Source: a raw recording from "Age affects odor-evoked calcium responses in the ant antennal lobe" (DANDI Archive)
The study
The authors image odour responses in the antennal lobe of living clonal raider ants (Ooceraea biroi) to ask whether odour coding differs between nurse-like (about two weeks old) and forager-like (about two months old) ants. Ants received five general odorants, two alarm pheromones or paraffin oil solvent; odours were at 3% or 48%.

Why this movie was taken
It is one trial of that collection, not chosen for what it shows: a 61-day-old line B worker given 3% 3-hexanone, a general odorant, triggered from 2.4 to 7.4 s (raw file: at 3 s). GCaMP6s in Orco-positive olfactory sensory neurons reports calcium in their axons in the glomeruli. Right lobe; up lateral, right anterior. Two-photon imaging, 40 volumes 1.21 s apart, 0-47.18 s. Top: mean of 4 planes 25-70 µm deep; bottom: 85-130 µm. Left: fluorescence, contrast set per row; right: dF/F against the first 3 volumes (dark grey none, brighter a rise, black a fall). Pixel 0.385 µm; each panel about 148 µm wide. Only 8 of 33 planes are used, so some glomeruli are missed. Planes are aligned in x and y only; depth motion can give flicker or lobe-wide mottling, and bleaching slow dimming; neither is corrected.

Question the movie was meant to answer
Does calcium in the sensory axons change around the odour stimulus, and if so where, when and in which direction?

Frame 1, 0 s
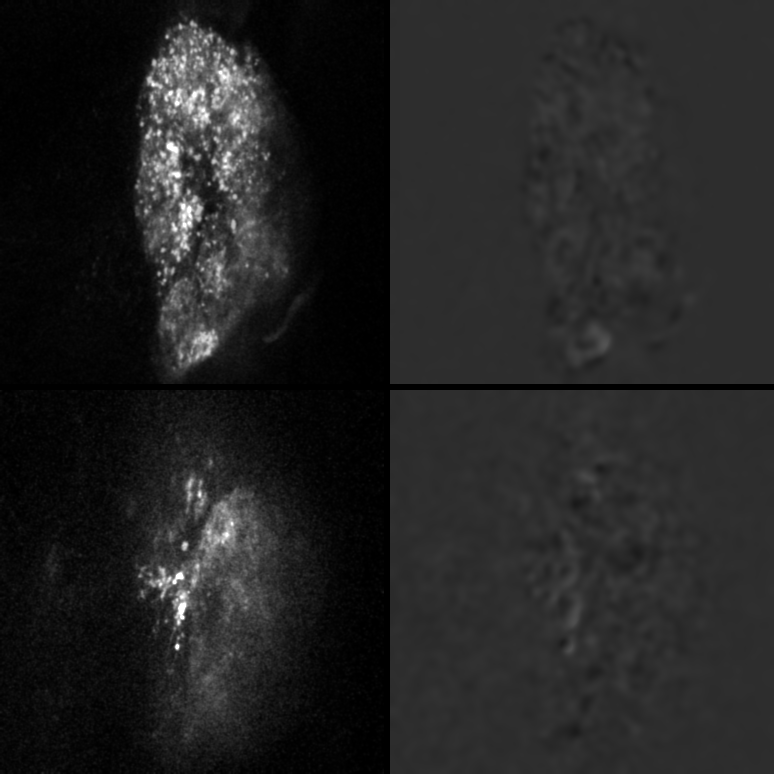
The antennal lobe is the ant's first olfactory relay: sensory neurons in the antenna send axons into glomeruli, where they synapse onto projection neurons and local interneurons. In insects generally, axons sharing a receptor converge on one glomerulus, so an odour is encoded by which glomeruli become active. Here GCaMP6s sits only in the Orco-positive sensory axons, so brightness reports calcium in the input, shaped by spiking and any presynaptic inhibition, and not the lobe's output. The trial asks which axons respond to a low dose of 3-hexanone, a ketone that probably binds only some of the receptors.

The odour has not yet arrived, and the axons are at rest. Their resting fluorescence fills the superficial lobe with dense bright puncta, probably axon terminals and varicosities, broken by a dark central gap. Deeper, a punctate posterior cluster borders dimmer, more diffuse neuropil anteriorly. These differences reflect sensor level, axon density and depth as well as calcium, so bright does not mean active.

The dF/F is nearly flat, partly because this volume belongs to its own baseline. A faint partial ring at the medial end of the superficial lobe is slightly above baseline; it could be spontaneous activity in one glomerulus or a small depth shift.

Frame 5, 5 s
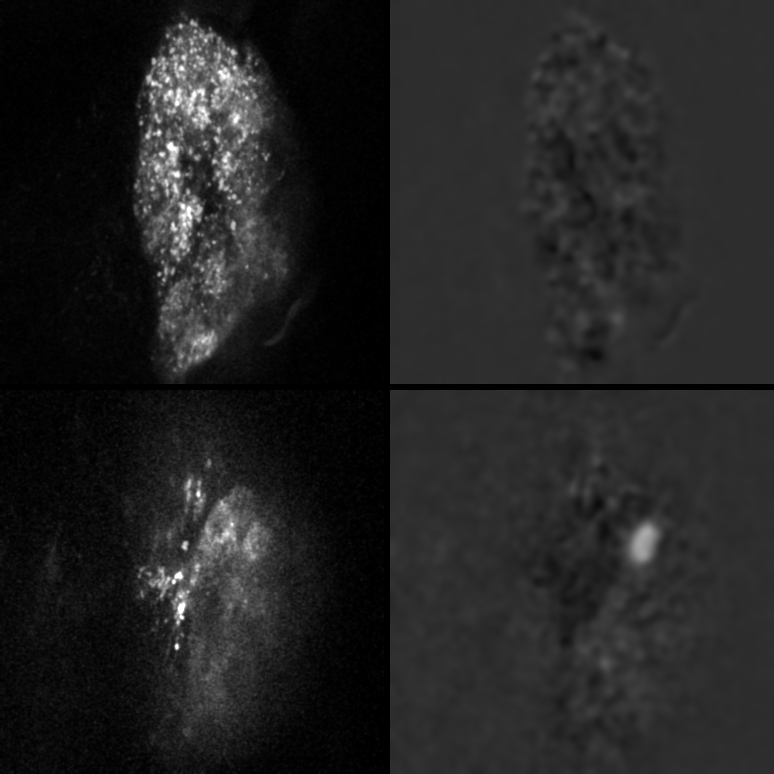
The odour has now driven calcium into one compact cluster of sensory axons, most likely the terminals filling a single glomerulus. In the deep planes, a sharply bounded patch about 9 by 16 µm brightens near the anterolateral edge, its raw fluorescence about 54% above rest, just anterior to a patch already bright at rest. 3-Hexanone probably activates a receptor shared by these axons, whose spikes open presynaptic calcium channels. In this ant's isopropanol trial the same site does not rise, so airflow alone is an unlikely cause.

At 3.6 s, 1.2 s after the trigger, the site was only about 10% above rest, probably the first sign of the response though hard to see against the flicker; it is strong by 4.8 s. Odour delivery, transduction, GCaMP6s rise time and the 1.2 s sampling could all contribute to that lag.

The other imaged axons show no comparable rise yet, so early input is sparse at this low dose, though skipped planes could hide responders. Mottling and slight darkening elsewhere resemble pre-odour flicker and do not establish inhibition. The medial ring at 0 s has faded and darkened, so it was not a sustained response.

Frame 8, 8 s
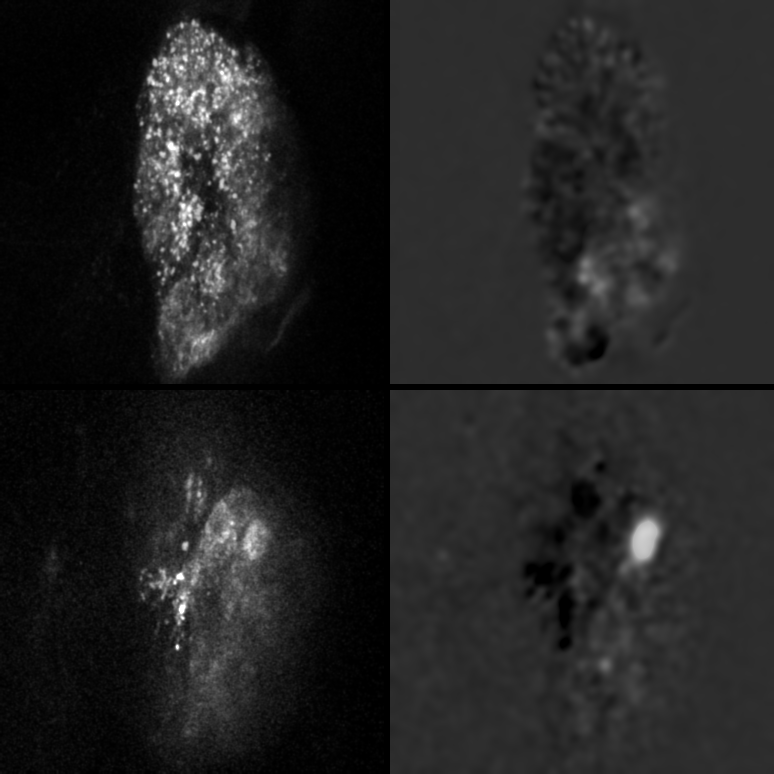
The responding axons keep accumulating calcium throughout the odour pulse. The anterolateral glomerulus strengthens through 6 and 7 s and by 8.5 s, about a second after the trigger ended, its fluorescence is about double its resting level, while its edges stay in place. In the raw fluorescence it now stands out as clearly as the resting-bright patch beside it. Sustained firing probably loads the terminals; lingering odour and slow calcium clearance or GCaMP6s decay could explain why no fall has started.

A second group of axons probably responds too. In the superficial lobe, just lateral to its medial tip, a compact patch about 17 by 7 µm jumps to about 36% above rest at 6 s, one volume after the deep glomerulus, and reaches about 45% at 8.5 s. The nearby medial tip darkens, so displacement may contribute, but the same site brightens in another 3-hexanone trial of this ant and not in its isopropanol trial, which favours recruitment by the odour. The fainter, more diffuse brightening anterior to it is less certain.

The deep posterior puncta darken mildly at 6-7 s, then abruptly in one volume at 8.5 s. They also darkened at 1.2 s, before the odour, and so sudden a loss across separate puncta suggests the tissue moved in depth; presynaptic inhibition is possible but not shown.

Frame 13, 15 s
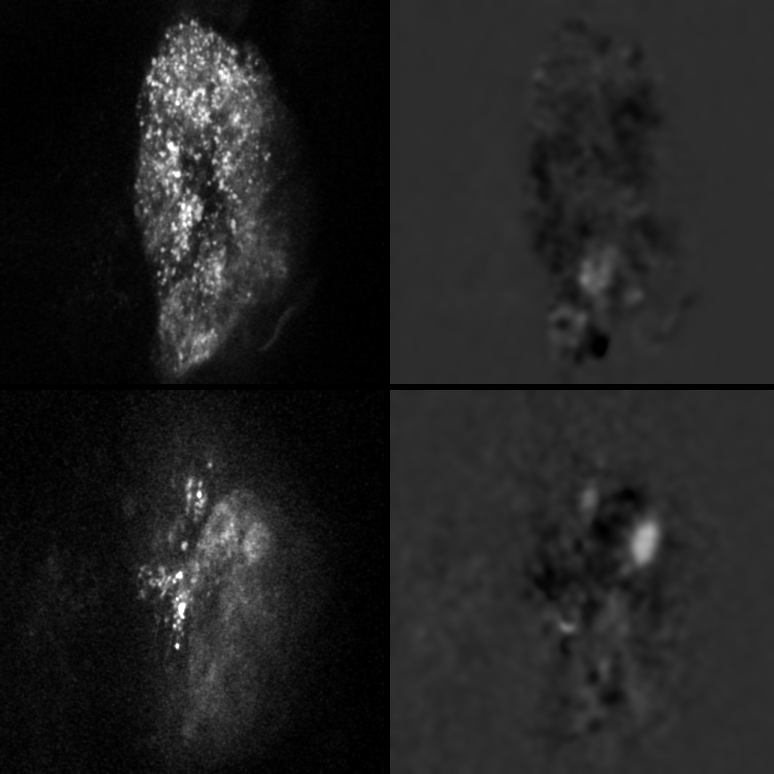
The responding glomerulus has begun to recover, but its axons clear calcium slowly. Its signal holds near its peak only through about 10 s, is already falling at 11 s, and by 14.5 s, some 7 s after the trigger ended, is down from about 100% to about 58% above rest, still the strongest rise in the imaged planes. The fading patch stays in place without spreading to neighbours, as expected if one group of axons is returning to rest. GCaMP6s decay alone usually takes no more than a few seconds (time constant about 0.7 s after single spikes in mouse sensory neurons, PMC5898788), so lingering odour, continued firing or slow calcium extrusion probably prolongs the response.

The second, medial superficial patch falls in the same period, from about 44% to 30% above rest, a time course like that of a responding glomerulus. The diffuse brightening anterior to it is gone by 14.5 s, so wider recruitment there remains uncertain.

The deep posterior puncta partly recover at 9.7 s, darken together again at 11 s, then return to strong raw brightness. Such rapid reversals across separate puncta strengthen the case for depth movement over presynaptic inhibition.

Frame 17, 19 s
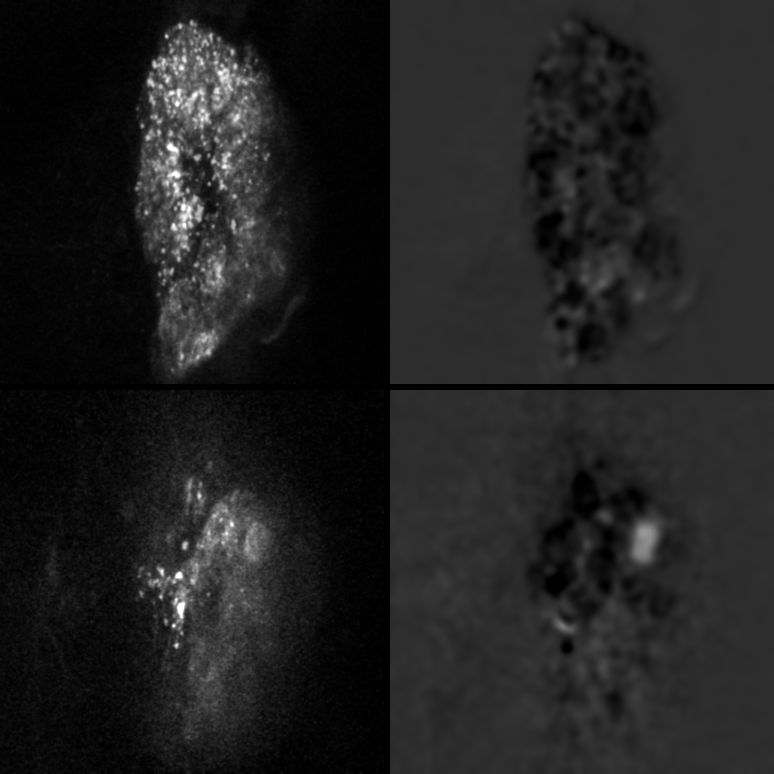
The responding glomerulus continues to recover slowly. At about 19 s, some 12 s after the trigger ended, its axons still give the strongest calcium signal in the imaged planes, a little over 40% of the peak. The fall remains gradual and confined to the same site, with no second rise. So long a tail makes sensor decay alone an unlikely explanation; odour lingering in the antenna or airstream, persistent receptor-neuron firing, as strong odour pulses cause in flies (PMC4994068), or slow calcium removal remain possible, and axonal calcium alone cannot separate them.

The deep posterolateral puncta sit slightly above baseline until 17 s, then darken abruptly at 18 s along with neighbouring puncta, and the superficial lobe becomes mottled at 19 s. This looks like another depth shift, which may also explain the glomerulus's blockier outline, so the last step of its decline is less certain. Its signal survives the shift, however, supporting a real calcium response. The medial superficial patch also stays above rest, at roughly 15-25%, while the lobe around it dims, so its axons probably share the slow recovery.

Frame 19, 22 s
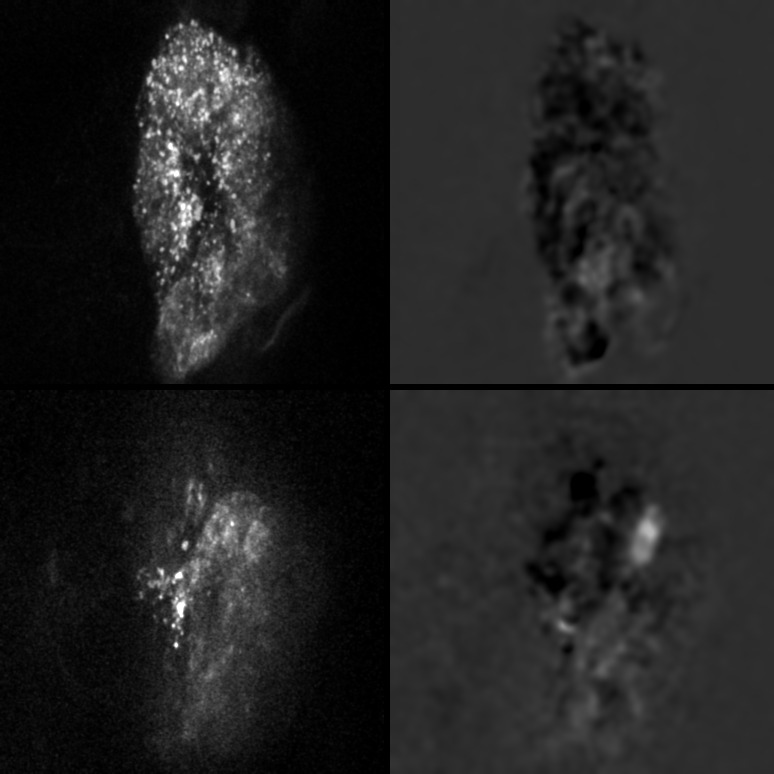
The responding glomerulus still holds raised calcium some 14 s after the trigger ended, and its axons show no clear further decline over this interval. The patch stays at the same anterolateral site and remains the strongest compact rise in the deep planes. At 22 s, however, it lengthens laterally and brightens near its middle, while its medial half is weaker. Axons of one glomerulus would be expected to decay roughly together, so this new unevenness more likely reflects a different optical slice through it than renewed firing or spread to a neighbour.

The surrounding tissue supports that reading: the deep medial neuropil becomes faintly brighter and streaked just as the superficial medial tip darkens, and paired bright and dark edges persist around the deep posterior puncta. The medial superficial patch is still about 25% above rest, little changed since 15 s. Its slight broadening comes with this mottling, so it reads as the tail of an earlier response and late recruitment of more axons is not established.

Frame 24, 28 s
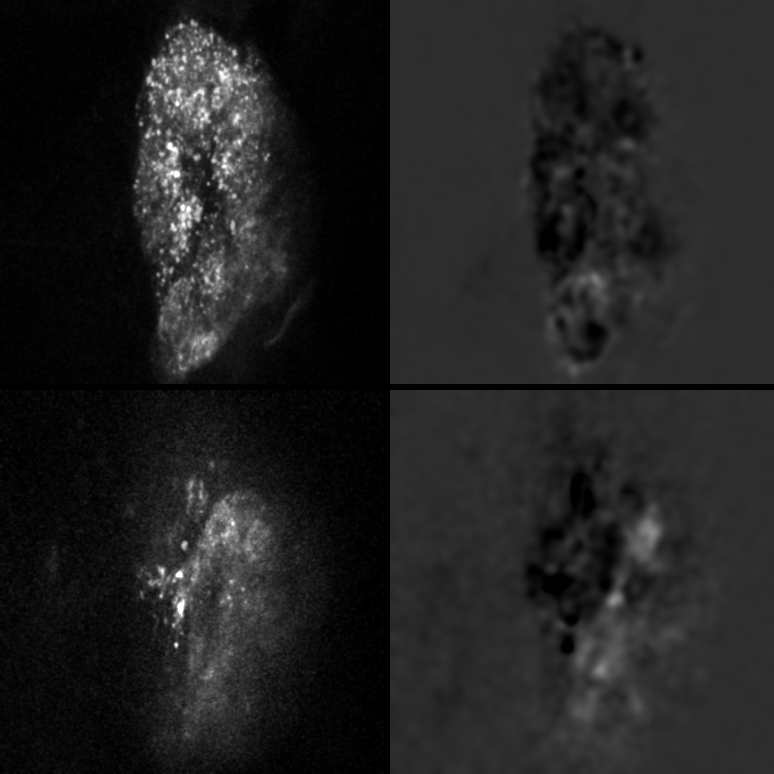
The responding glomerulus has resumed its slow recovery. Calcium in its axons holds at about 23 s, then drops from roughly 50% to 30% above rest, mostly between 24 and 25 s, and stays level as a dimmer, more diffuse patch at 28 s, some 20 s after the trigger ended. It stays at the same site and is still the largest compact rise in the deep planes. Slow calcium clearance or weak continued firing could sustain this tail, though imperfect return to the baseline depth may now contribute to it.

At 24 s a thin streak ending in a bright spot appears posteromedial to the glomerulus, and the deep medial neuropil brightens. The streak could be an axon bundle, but it appears in one volume, just as the posterior dark patches briefly weaken, and then persists. That favours tissue shifting into a new optical slice over calcium spreading along axons or late odour recruitment, and it means the glomerulus's step at 25 s need not all be calcium loss. The superficial medial tip, with a faint bright rim around a dark core, again suggests displacement, not a response.

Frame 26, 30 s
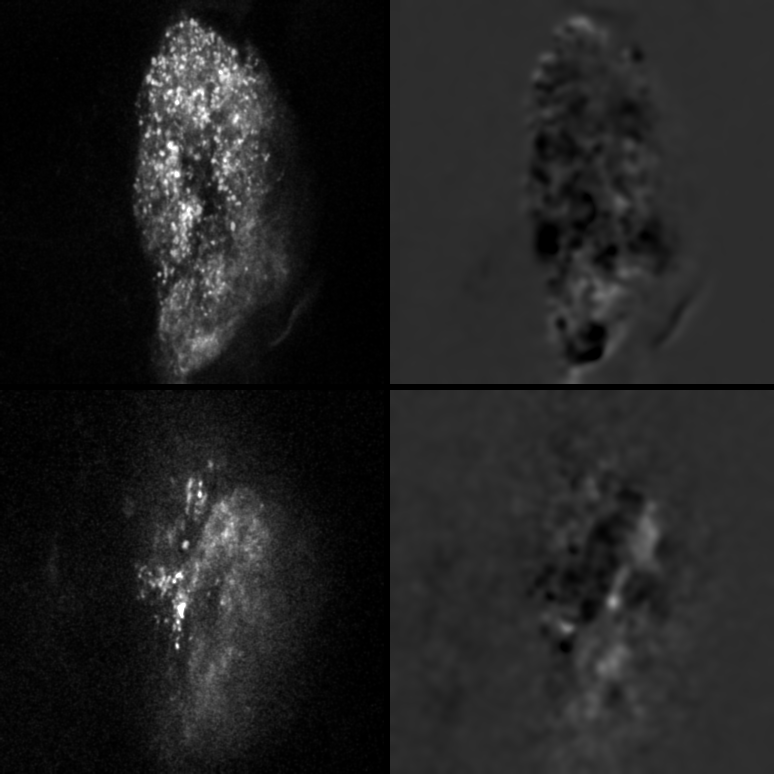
The responding glomerulus is still above its resting calcium some 22 s after the trigger ended, but its signal is weaker. The patch is little changed at 29 s, then at 30 s dims and narrows toward its anterior edge as the resting-bright neuropil just posterior to it falls below baseline. Continued calcium clearance probably contributes, but the lopsided change suggests that part of this step is a new optical slice, so it cannot be read as a decay rate.

The deep posterior axon puncta brighten back toward baseline over the same two volumes, with one small bright-dark pair remaining. Recovery this quick across separate puncta again argues against lasting presynaptic inhibition. The streak and its bright spot persist as the puncta recover, so one uniform depth shift does not explain everything; local tissue deformation is likely, and axonal calcium there remains possible. The deep medial neuropil brightens at 29 s and fades at 30 s, too brief to count as late recruitment.

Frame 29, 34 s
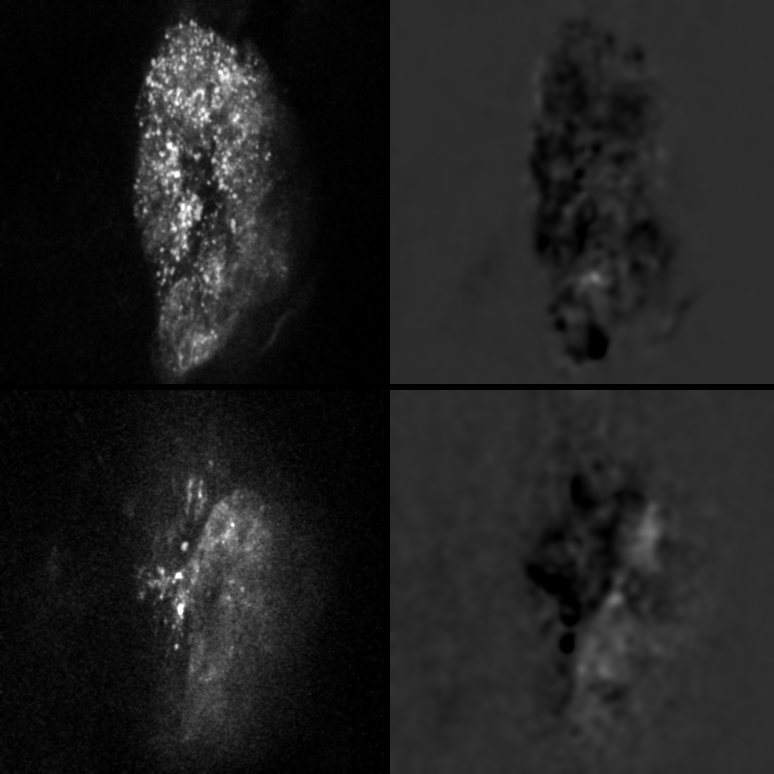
The responding glomerulus keeps a small calcium elevation about 26 s after the trigger ended, with no clear further decay. Its axons give a similar weak signal from 30 to 34 s at the same anterolateral site, about a fifth of the peak. The patch only broadens slightly toward its posterior side at 34 s, too little and too late to suggest renewed firing. A slow residue of calcium is plausible, but at this amplitude an offset from the baseline depth could supply part of the signal.

That offset is evident at 34 s. The deep posterior puncta, partly recovered at 33 s, abruptly darken together, while the medial neuropil beside them brightens slightly. Opposite changes across a tissue border in one volume fit a new optical slice better than inhibition of one axon group and excitation of another. The posteromedial streak shortens in that same volume, which further weakens the case for axonal calcium there. The superficial medial tip stays dark. The medial superficial patch beside it stays about 15% above rest, a weak tail with no sign of new recruitment.

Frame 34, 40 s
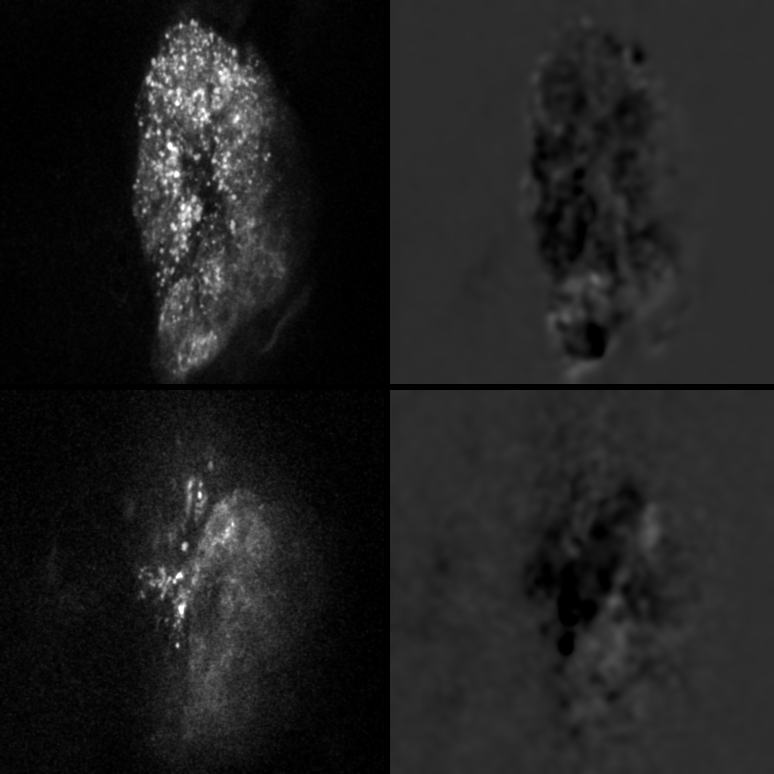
The responding glomerulus is close to rest, with only a weak calcium signal left in its axons some 33 s after the trigger ended. The patch loses its posterior part from about 35 s and shrinks to a thin, dim strip along its anterior side by 40 s, with no rebound. Slow calcium clearance probably contributes, but axons of one glomerulus should fade together, so the one-sided loss again points to displacement.

The deep posterior puncta now stay dark throughout the interval, so the earlier argument from quick recovery does not apply here. Inhibition or bleaching could contribute, but the bright edge that appears outside the dark superficial medial tip at 36-38 s shows tissue shifting, and a lasting offset is the simpler reading. The medial neuropil dims at 35 s, brightens again, then dims at 40 s, and the posteromedial streak briefly meets the glomerulus at 35 s before fading. Neither establishes late recruitment of axons.

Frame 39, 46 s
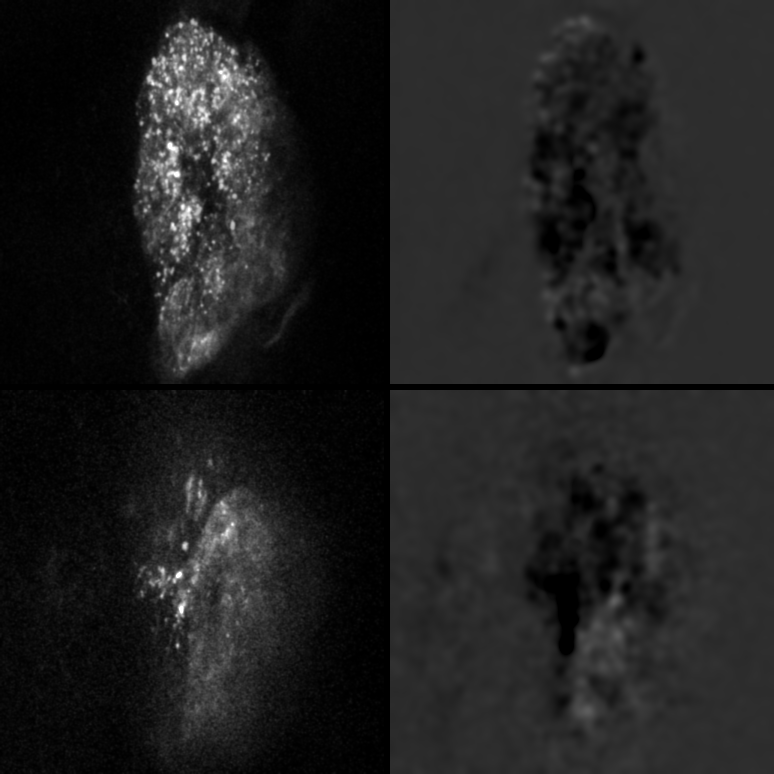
The responding axons have almost returned to resting fluorescence by 46 s, about 39 s after the trigger ended. The glomerulus's residual strip is slightly stronger at 41 s, weakens again, is barely distinguishable at 45 s and remains only as a faint line at 46 s. That small reversal is within the flicker, so it does not indicate renewed firing. Over the whole trial, the strongest response is the rise in this anterolateral glomerulus, fast at onset and slow to recover; the medial superficial patch, which rose during the pulse and is now within a few percent of rest, is a probable second, weaker one. Two sites in the imaged planes fit sparse receptor input at this dose.

No other axon group shows a convincing late response. The lateral puncta in the deep planes darken sharply at 44-45 s and partly recover by 46 s, as a bright rim outside the superficial medial tip comes and goes, so displacement again fits better than inhibition. The posterior puncta stay dark and the medial neuropil brightens beside them, which a lasting depth offset could explain; bleaching may add to the broad superficial darkening.

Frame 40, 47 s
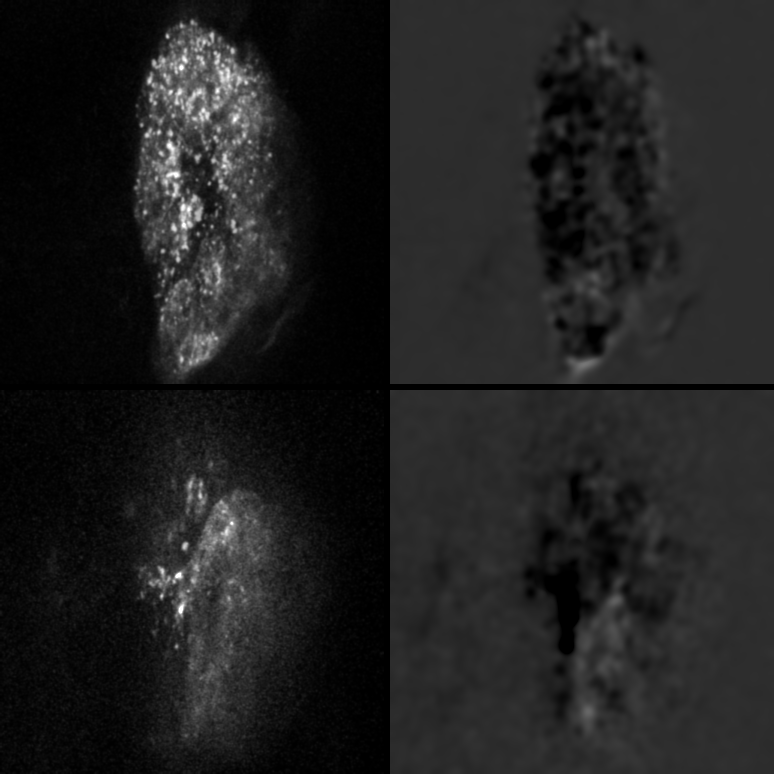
The responding axons end the trial close to their starting fluorescence. Some 40 s after the trigger ended, the anterolateral glomerulus keeps only a faint, diffuse trace, no stronger than the surrounding flicker. The lobe as a whole has dimmed by about 10%, so a comparably small calcium elevation could be hidden by bleaching or displacement, and full recovery is not shown.

The other changes in this last volume fit tissue movement, not new sensory input. A bright rim returns just outside the dark medial tip of the superficial lobe, and the thin fibre lying outside the lobe anteromedially gains paired bright and dark lines, as a small shift would produce. The superficial darkening breaks into a new pattern of spots within one volume, too quickly for bleaching alone, although bleaching may lower the overall level. The deep posterior puncta stay dark and the medial neuropil beside them stays slightly bright, consistent with a lasting offset; inhibition of those axons is not excluded, but nothing here demonstrates it.

